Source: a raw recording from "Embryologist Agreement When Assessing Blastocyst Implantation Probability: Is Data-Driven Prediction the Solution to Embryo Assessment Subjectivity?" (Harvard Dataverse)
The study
143 time-lapse recordings, each of one human IVF embryo. Embryologists and a computer model graded the videos for implantation probability, to study agreement between assessors. There are no treatment or control groups. The grade and outcome of this embryo are not given.

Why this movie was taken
It is one recording of the collection, not chosen for any particular event, and may be uneventful. One living embryo sits in a round culture microwell of a time-lapse incubator (EmbryoScope-type, inferred); the large ring is the wall of the well. Grey is label-free transmitted light at one focal plane, with no fluorescent marker, so anything out of focus may be missed. There are 463 frames, about 15.1 min apart (slightly uneven), from 1.1 h to 117.1 h on the instrument's clock; frame 100 = 26.2 h, 200 = 51.3 h, 300 = 76.3 h, 400 = 101.3 h. Clock zero is inferred to be insemination. No treatment is recorded; insemination method, culture conditions and pixel size are unknown. Made from compressed video, shrunk to 360 px, corner labels blanked, one fixed contrast, no registration. Abrupt whole-field changes of position, focus or brightness are probably from the instrument or dish handling.

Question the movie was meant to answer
How does this embryo's appearance change over the recording, and when does each visible change occur?

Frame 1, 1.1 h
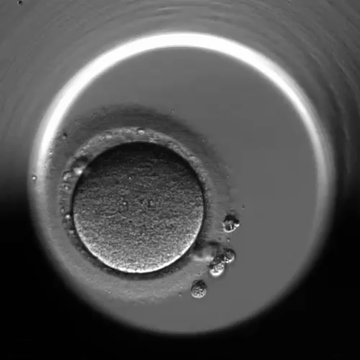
A freshly inseminated human egg is being filmed, a single large cell inside the zona pellucida, the glycoprotein shell that sperm bind and that later holds the dividing cells together. In human eggs generally, sperm entry triggers calcium oscillations that complete meiosis II, expel a second polar body and release cortical granules that harden the zona. Pronuclei then form, move together and break down before the first mitosis at about a day. Early cleavages split the cytoplasm without growth and run largely on maternal RNA and protein until the embryonic genome takes over around the four- to eight-cell stage; compaction and a fluid-filled blastocyst follow by day five. The recording tests whether, and when, this embryo passes each step.

At 1.1 h the egg is still undivided: its membrane is smooth and round, its cytoplasm evenly granular, and no pronuclei are resolved, as expected this early. The tiny central specks are too small to be pronuclei. No polar body can be identified with confidence; the rounded body at the egg's upper-left edge could be one, or an adhering cumulus cell. Only a few probable cumulus cells remain around the zona, so the egg was stripped early, which suggests ICSI but does not prove it. Fertilization itself is not yet demonstrated.

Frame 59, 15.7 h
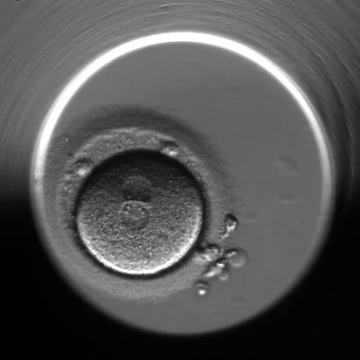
The egg has completed meiosis and become a zygote: two pronuclei now lie side by side near its centre, the expected signature of normal fertilization. The likely second polar body forms very early: the smooth egg surface bulges at 1.9 h, and by 2.4 h a small separate body sits there and persists. That makes the earlier uncertain body likely the first polar body rather than a cumulus cell. Over the same hour the egg shrinks slightly and the perivitelline space widens, consistent with activation.

Pronuclei are first visible as two faint patches, already close together, around 7.1 h. The better-focused one has a round outline by about 8 h, and both become clearer and larger as envelopes form around the decondensing parental chromatin. By 10.9 h small inclusions, probably nucleolar precursor bodies, are visible in that pronucleus. In other zygotes, sperm-derived microtubules draw pronuclei together, and DNA replication occurs during this stage; neither is directly visible here. At 15.7 h both envelopes remain intact. The neighbouring probable cumulus cells are blebbing, suggesting degeneration.

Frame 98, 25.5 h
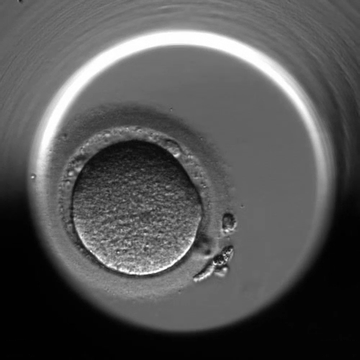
The zygote has left interphase and entered its first mitosis: both pronuclei are still intact at 24.5 h, only faint ghosts remain at 24.7 h, and nothing is left by 25.0 h, so their envelopes broke down within about half an hour. No furrow has formed yet at 25.5 h.

Before that, the pronuclei stay pressed together and enlarge slightly, and by 20.7-22.2 h the nucleolar precursor bodies of both are gathered along their shared border, where they stay until breakdown. Work on human and bovine zygotes shows that such clustering marks chromatin gathered at this interface near the centrosomes, where microtubules can capture both parental genomes quickly and with fewer errors. Here it suggests the genomes were well placed. Breakdown is probably driven by CDK1-cyclin B, and a spindle is presumably assembling, though it is not resolved.

The cortex changes with it: the round outline becomes slightly faceted at 23.7 h, is most deformed, with flat sides and shallow dents, at 24.7 h as the envelopes vanish, and is elongated and smoother by 25.5 h. Cytoskeletal remodelling at mitotic entry probably explains this. The cytoplasm also looks coarser, though focus may contribute. The outer cumulus cells' blebs collapse, consistent with their death.

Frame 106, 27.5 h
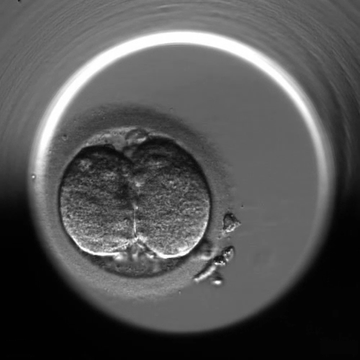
The zygote completes most or all of its first cleavage, becoming two similarly sized blastomeres. Until 26.7 h it stays undivided, and its faceted outline smooths into a near-circle, consistent with mitotic rounding as actomyosin tension rises. Chromosome alignment and anaphase probably occupy this quiet period, but no spindle or chromosomes are resolved.

Division itself is fast. By 27.2 h the cell has lengthened against the zona and a furrow cuts deeply from one side, while the opposite cortex is only flattened and ruffled. By 27.5 h that side is indented too, and a membrane boundary separates the halves. Spindle signals probably activated RhoA at the equator, driving an actomyosin ring, with new membrane added behind it. The boundary blurs toward the first-furrowed side, so final abscission is unproven.

Small blebs or fragments sit in the later cleft; whether they persist is undecided. A rounded body at the other cleft is probably a displaced polar body. Daughter nuclei are not yet visible.

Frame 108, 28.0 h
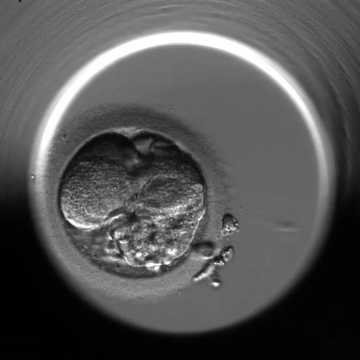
The embryo's cortex is not settling after cleavage: one blastomere becomes violently irregular while its sister stays smooth. By 27.7 h the pair has shifted inside the zona, the smooth cell drawing back from it and widening the perivitelline space, while blebs gather at the cleft and the other cell's nearby surface roughens. By 28.0 h that cell's lower half is a lumpy mass of vesicle-like bulges with an angular outline. A curved boundary, meeting a notch at the outer edge, seems to separate it from a smoother lens-shaped region above.

Blebs form where actomyosin pressure pushes membrane off a weakened cortex, and such instability is common around cytokinesis. The mass could therefore be a blebbing, fragmenting part of one cell, ruffled furrow membrane rotated into view, or a third cell from a multipolar or abnormal division. Lysis seems less likely, since the outline remains bounded. The earlier reading of a clean two-cell division is now provisional, but the blebs noted then have persisted and spread.

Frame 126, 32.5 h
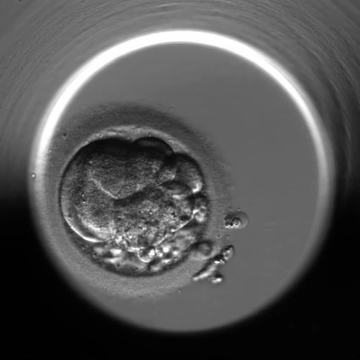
The embryo is partitioning its cytoplasm abnormally: at least three large cell-like compartments are separated by 28.5 h, little more than an hour after the first furrow, with the domed edge of the third already showing at 28.2 h. Human two-cell blastomeres usually take roughly 10-12 h to divide again, so a normal second cycle is unlikely. The third-cell explanation gains support, and the earlier clean two-cell reading now looks wrong. A multipolar spindle could have split the zygote directly into three, but large anucleate fragments remain possible because no nuclei are clearly resolved.

Fragmentation is real too. From about 29 h small vesicles gather in the perivitelline space beneath the cells, and they persist through 32.5 h, probably as blebs that pinched off rather than being retracted. Meanwhile the compartments slide and reshape: a smaller rounded body stands apart by 30.2 h, and several more bulge along one side by 32.5 h. The roughest large cell becomes somewhat smoother by 31.7 h, suggesting partial cortical recovery. Overlap prevents a secure cell count. In other embryos, reaching three cells within five hours of the first cleavage is associated with impaired blastocyst formation and implantation (PMC11180787), and multipolar first mitoses missegregate chromosomes (PMC9643329).

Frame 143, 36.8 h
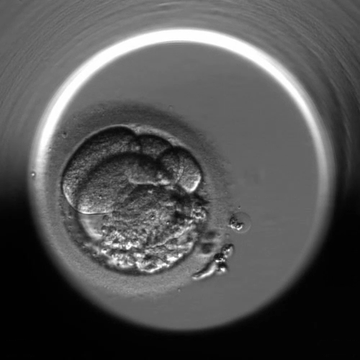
The embryo is rearranging its unequal compartments, with no clear new division. From 32.5 to 34.0 h the large smooth cell withdraws from the lower zona and rounds into an oval, deepening the cleft with its neighbour. Its cortical tension probably exceeds its adhesion to neighbours, as is usual before compaction.

As it withdraws, the edge of another cell emerges beneath it. From 34.7 h a shadow crosses the smooth cell, and by 36.8 h it has sharpened into an arc that appears to join that edge. An overlapping rounded cell sliding or turning in the stack explains this best; a furrow is less likely because both outlines run past each other, though a hidden division cannot be excluded.

The bodies along one side also regroup, leaving a few smoother compartments, through movement, partial resorption or fusion. The vesicles beneath become finer and more tightly packed but persist, so fragmentation is not being reversed overall. No nuclei are resolved, leaving the true cell number uncertain.

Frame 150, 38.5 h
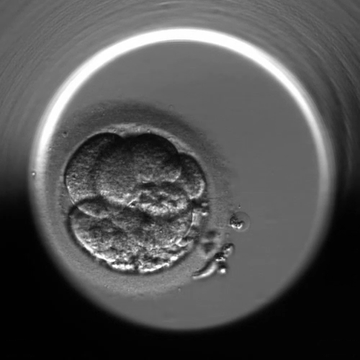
The embryo has probably entered its second round of cleavage, nearly 11 h after the first furrow and close to the usual human two-cell interval. The clearest candidate is the smooth overlapping cell. At 37.8 h its edge is still one unbroken arc; 15 min later, at 38.0 h, that arc is deeply pinched into two lobes. The lobes move apart, the lower one forming a lens where it passes beneath an outer cell, and by 38.5 h a cleft at the zona separates the upper cells from the lower ones. A pinch followed by separation at this speed fits a cleavage furrow better than the slow sliding seen earlier, though a rolling stack could contribute.

The rough central compartment changes at the same time. It first rounds up, its outline becoming sharper between 36.8 and 37.8 h, as expected when cortical tension rises at mitotic entry. By 38.0 h it has abruptly shortened, and new boundaries delimit compartments beneath it that push the fragments toward the zona. It becomes vesicular from 38.3 h, suggesting renewed blebbing around division. With no nuclei resolved, parentage, cell number and chromosome distribution remain uncertain.

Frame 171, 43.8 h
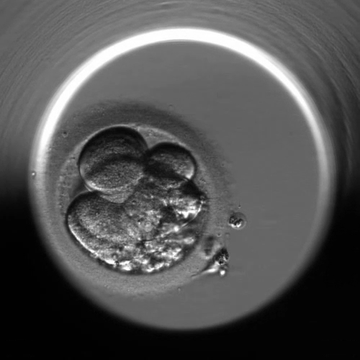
The embryo first settles after its second cleavage round, then part of it becomes unstable again. By 39.3 h the shifting mass has resolved into about four major compartments: overlapping upper cells, a smaller neighbour, a lower cell and a rounded side cell. Their close contacts and steady outlines through 42.0 h suggest interphase, and the persistence of this arrangement supports the earlier reading of cleavage at about 38 h, although no nuclei are resolved.

The change comes late. At 42.8 h the side cell's clear border breaks up and its upper part pushes across the smaller neighbour. By 43.8 h it is a coarse, irregular mass, its boundary with the lower cell is blurred, and vesicular material fills more of that side. Meanwhile the upper cells round up and pull away from the zona, as higher cortical tension or loss of neighbour support would produce. Blebbing and fragmentation fit best; an asynchronous division, collapse or a shift in the stack remains possible.

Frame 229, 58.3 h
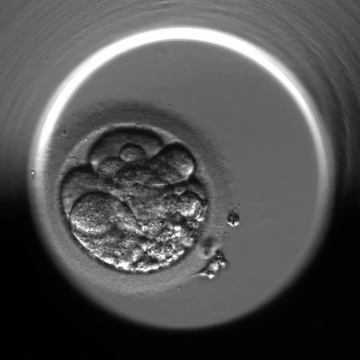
The embryo holds a long, mostly quiet interphase-like state, then probably begins a third round of cleavage. After some reshaping through 48.6 h, the large upper cells and lower cell keep their outlines and press together along a flattened contact through 53.6 h, while the central cell stays coarse beside persistent fragments. The survival of these compartments argues against general collapse at 43.8 h.

At 55.8 h the upper cells flatten and a thin boundary is visible between the lower cell and the central material. The main change then takes well under an hour: a partition crosses one of the large upper cells at 56.6 h, and by 56.8 h smaller compartments have appeared on both sides, including one newly visible at the zona, while the lower cell is subdivided too. By 58.3 h several small compartments have replaced the large ones. New membrane between daughter cells best explains the partition, although no furrow is seen cutting in and rolling may contribute. Small round bodies over the upper cell could be fragments or tiny blastomeres.

That is roughly 18-19 h after the second round, somewhat longer than usual. Human genome activation is typically under way around this stage, but cannot be seen here. No nuclei are resolved, so cell number remains uncertain.

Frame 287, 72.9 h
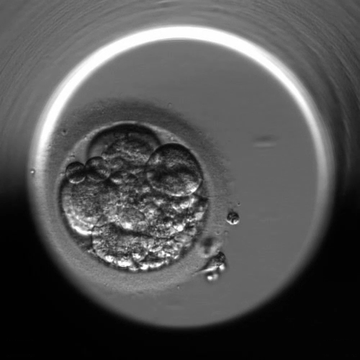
The embryo rests in an interphase-like state, then becomes active again, probably through asynchronous cleavage mixed with blebbing. From 60.9 to 67.1 h its large cells keep their places. Round discs overlie the upper and side cells from 62-63 h, but they are not nuclei: the one over the side cell can be followed from a small body at the cleft near 60-61 h as it slides across that cell, and later emerges at the embryo's edge. They are fragments or tiny blastomeres carried over their larger neighbours.

The quiet ends abruptly. Between 67.1 and 67.4 h a deep cleft cuts into the large coarse lower compartment from the zona side, leaving a rounded cell next to the side cell and a coarse remnant drawn back from the zona. Cytokinesis fits this speed, though rapid retraction of one cell past another could look similar. The upper cell follows, pulling in part of its outline by 69-70 h. By 70.4 h the rounded cell and the side cell overlap so closely that they look like one; simple overlap explains this best, but regressed cytokinesis is possible. By 72.9 h an inner arc in the upper cell suggests another overlapping cell, and two small bodies sit at the edge, one of them the former disc.

Debris-like vesicles persist. Clefts stay sharp, so compaction, which depends on E-cadherin adhesion and cortical tension, has not visibly begun; it usually comes later.

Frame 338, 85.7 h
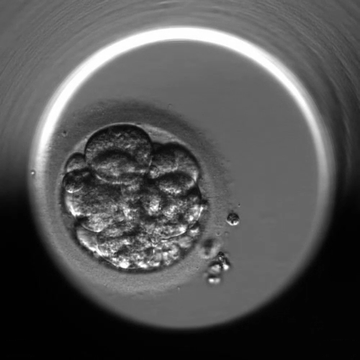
The embryo is still cleaving rather than compacting: it rests, its cells round up, and several compartments then rearrange, probably in an asynchronous fourth round of division. Through 77.2 h the large cells keep their places. By 79.4-81.4 h the side cell on the left has become a rounder disc and clefts open at the centre, as rising cortical tension before mitosis could produce. The inner arc in the upper cell becomes a distinct rounded body, supporting the overlapping-cell reading.

Change then speeds up. By 83.5 h smaller, irregular compartments replace the rounded side cell, and by 85.7 h boundaries subdivide the upper right cell while the lower mass spreads into space beside the zona. Cytokinesis fits best, but no furrow is caught, and rolling or renewed blebbing could contribute.

The two small bodies persist, so they are stable fragments or tiny blastomeres, not transient blebs. Human embryos often begin compacting around this age; here the sharp outer clefts show that adhesion has not yet flattened the cells together. Fragmentation or chromosome errors could be delaying it.

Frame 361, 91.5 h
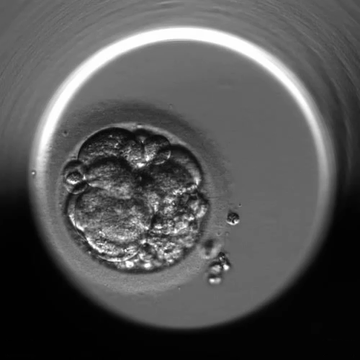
The embryo finishes a burst of probable cleavage, then some cells begin to join more closely, perhaps the first, partial step of compaction. At 86.7-87.7 h several smaller cells are outlined on the left, supporting the recent division reading. From 88.5 h their borders fade, and by 91.5 h they form one broad, smooth-edged mass beside the coarse fragments. In compacting human embryos, actomyosin contractility draws cells together while E-cadherin maintains their contacts. Regressed cytokinesis, fusion or a large cell rolling into view could also produce this mass; no nuclei distinguish them.

Above, the cells remain individual. A small cell emerges from the upper right group, rounds up by 88.5 h and presses against its neighbour by 89.5 h. By 91.5 h several small overlapping lobes occupy that site, probably from division or blebbing. The deep clefts there and the unincorporated fragments mean that any compaction is incomplete. The two persistent small bodies on the left now overlap but remain outside the mass.

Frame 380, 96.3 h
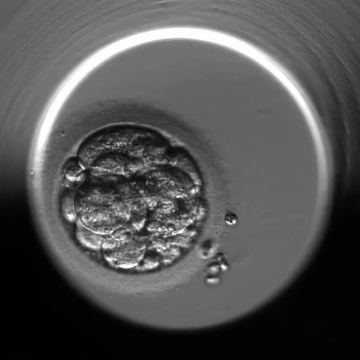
The embryo is not holding together on the left: the broad mass breaks back into separate cells, so the earlier hint of compaction there now looks wrong, or at best transient. Faint boundaries cross it at 92.2-93.0 h, overlapping arcs follow at 94.0 h, and by 94.8 h a rounded cell with a tapered top stands between clear clefts. The left cell then draws back from the zona by 95.5 h, and by 96.3 h smaller cells or large fragments occupy the vacated space around a large central compartment. Asynchronous cleavage, with cortical tension outweighing adhesion, fits best; cells rolling through the stack could contribute, and no furrow or nuclei are resolved.

The top behaves differently. Its small lobes lose definition from 94.0 h, and the outline becomes one broad, smooth arc by 96.3 h. Local adhesion, lobe resorption or a cell sliding over them could explain this. Fragments persist. Loose cells at four days are later than the usual morula stage, about 84-90 h in other time-lapse cohorts (PMC12652751), but the lack of a cavity is not a delay in itself, since full blastocyst formation there averages about 107 h even in euploid embryos.

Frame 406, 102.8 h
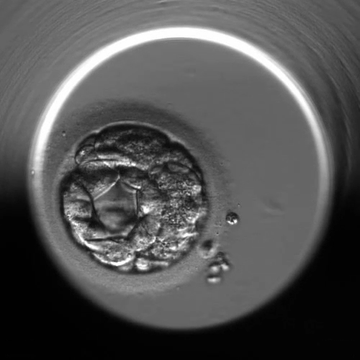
The embryo begins to cavitate: cells on its left draw together by 97.3 h, and fluid opens a space between them, the probable start of the blastocoel. A small star-shaped gap appears by 99.5 h and grows steadily into a large polygonal cavity by 102.8 h. Several cells border it, their boundaries meeting at its corners, which favours an extracellular lumen over a vacuole. Growth of one space implies sealed contacts; in other mammalian embryos, tight junctions retain fluid that follows sodium pumped by Na⁺/K⁺-ATPase. Small rounded outlines at 98.5 h could be early lumens, vacuoles or cells.

The lining cells flatten and stretch, suggesting a trophectoderm-like epithelium under pressure. The upper cells and coarse right-hand mass lie outside it; they may be excluded, or include inner cell mass precursors. The embryo has not clearly expanded or thinned its zona. The cells that had come apart on the left have thus regained cohesion within a few hours, and cavitation at about 100 h is within the usual range.

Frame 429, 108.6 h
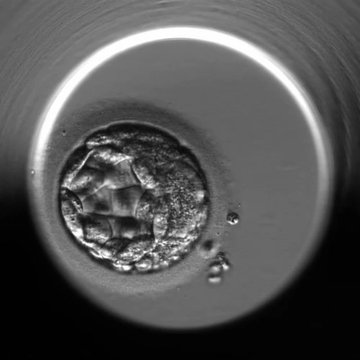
The embryo turns its early cavity into a larger blastocoel lined by more cells, with a brief setback on the way. Lining cells round up first: one beside the zona becomes nearly spherical within 15 min, by about 104.0 h, and by 104.5 h several more bulge into the cavity, as cells entering mitosis do. At 105.0-105.3 h a second body bulges beside the sphere, and by 106.1 h smaller cells occupy that place, so division is likely, though the body could be a rounding neighbour. From 105.3 to 105.6 h the lumen is less open and its edges are indistinct, consistent with a small, transient collapse, possibly from junctions leaking during division; a focus shift may contribute.

Recovery is quick. From 105.8-106.1 h thin boundaries cross the cavity, and by 108.6 h they form a mosaic of flat polygonal cells, probably trophectoderm seen face-on, although septa between lumens remain possible. This supports the epithelial reading and fits recent divisions. The lumen now reaches toward the upper cells, squeezing the small lobed body there against the zona, while the embryo itself barely widens. The coarse right-hand mass stays outside the cavity, and no distinct inner cell mass is resolved.

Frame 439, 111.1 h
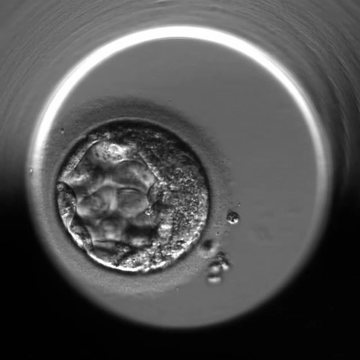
The blastocoel keeps filling, and the embryo begins to press its wall outward against the zona. The embryo widens only slightly, but its notched outline becomes smooth, the rounded bodies along its lower edge flatten, and the gap beneath the zona nearly closes by 111.1 h. Lining cells at the lower left thin into crescents, as an epithelium stretched by fluid pressure would. The zona itself is not clearly thinner, so this is early expansion.

The face-on mosaic persists, its straight borders softening into broader, domed outlines. That persistence favours trophectoderm cells over septa dividing the lumen. Along the border with the coarse mass, a lining cell stands out as an oval at 109.3 h and has flattened again by 110.3 h; no division is resolved. A small round vesicle appears near there at 110.3 h and is less distinct by 111.1 h, probably a bleb or cell fragment. The coarse mass remains broad and granular, so whether it contains inner cell mass or excluded, degenerating cells is still unresolved.

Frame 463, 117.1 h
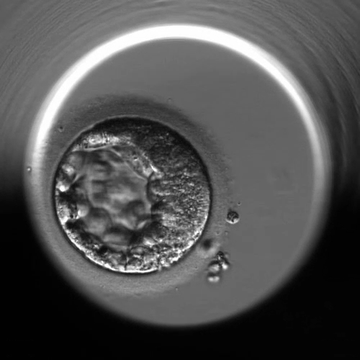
The embryo ends the recording as a cavitated, early-expanding blastocyst whose wall is becoming thicker and probably more cellular. Through 114.1 h the lumen stays open and the face-on cells keep a broad mosaic. At 114.1-115.1 h two neighbours each show a round disc, with a dark central spot clearest at 115.1 h, probably a nucleus with a nucleolus. This strengthens the reading of trophectoderm cells rather than septa.

Lining cells begin bulging inward on the left at 113.1 h and along the lower wall by about 113.6 h. The lumen then changes shape twice: near 114.6 h it pushes into the coarse mass, thinning it to a narrower band, and by 116.1 h that border has moved back. A rounded bleb or cell stands out at the upper border at 115.1 h but is transient, flattening into a lens-shaped cell by 116.1 h. By 116.1-117.1 h smaller rounded cells crowd the left and lower walls, narrowing the lumen. The outer contour does not retract and stays as wide as at 111.1 h or slightly wider, so general collapse is unlikely. Mitotic rounding and division fit the wall cells better, though no furrow is caught, and rotation could explain part of the shifting borders.

The coarse mass persists without a distinct inner cell mass, and no hatching is visible. Appearance alone cannot establish implantation potential.

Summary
A fertilized human egg divides its stored cytoplasm without growing, then its cells must adhere, seal and pump fluid to form a blastocyst. This zygote forms a probable second polar body at 1.9-2.4 h and shows two pronuclei from about 7 h, which vanish between 24.5 and 25.0 h as it enters mitosis. The first furrow cuts in at 27.2 h, but one side blebs violently by 28.0 h and at least three large compartments exist by 28.5 h, so first cleavage was irregular and fragments persisted. Further probable divisions come near 38 h, 56-58 h, 67-70 h and 81-87 h. Cohesion at 91.5 h is lost by about 95 h, yet cells draw together at 97.3 h and a cavity opens by 99.5 h. The cavity grows, falters briefly near 105.5 h as lining cells round up and probably divide, then presses the embryo's wall against the zona by 111.1 h. Sodium-driven fluid transport behind tight junctions, known from other mammalian embryos, probably powers this. At 117.1 h it is an early-expanding blastocyst with crowded lining cells.

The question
The movie answers this partly. The second polar body, pronuclear appearance and breakdown, the first furrow, fragmentation and cavitation can be timed directly, as the frames at 2.4, 7.1, 24.5-25.0, 27.2-28.5, 99.5-102.8 and 111.1 h show. The change from large compartments at 53.6 h to crowded small ones at 96.3 h, then to a cavity by 117.1 h, is also clear. Later cleavages are less secure, because cells overlap and nuclei are rarely resolved, but three abrupt steps stand out: a pinched cell at 38.0 h, a partition at 56.6 h and a deep cleft at 67.4 h. Compaction cannot be timed securely: a possible start at 91.5 h reversed. A distinct inner cell mass, chromosome content and implantation potential are not shown by this single focal plane.

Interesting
First, the embryo cavitated despite irregular first cleavage. In one cohort, only about 7% of embryos that reached three cells within five hours gave usable blastocysts, against 33% of controls (PMC11180787). Abnormal cells or fragments may have been excluded while competent cells built the epithelium; in other human blastocysts, expelled debris often differed in chromosome content from the embryo (PMC7539487). I am fairly sure of the irregularity, but unsure of exclusion. Live chromatin imaging and single-cell sequencing of the lining, coarse mass and fragments would test it.

Second, nucleolar precursor bodies gathered at the pronuclear border by 20.7-22.2 h, yet the first cleavage was irregular. Good chromatin placement may not prevent spindle or cortical faults. The clustering is moderately certain; the cause is a guess. Imaging spindle poles, chromosomes and cortical actomyosin in donated research zygotes would separate these faults.

Third, lining cells rounded from 104.0 h, about an hour before the cavity became indistinct, and smaller cells and a mosaic followed by 106.1 h. Division may briefly loosen junctions and leak fluid, though deflation or focus could also explain it. My confidence in division is moderate, and in the leak low. Multi-plane imaging with chromatin and junction markers plus a fluid tracer could show which comes first.

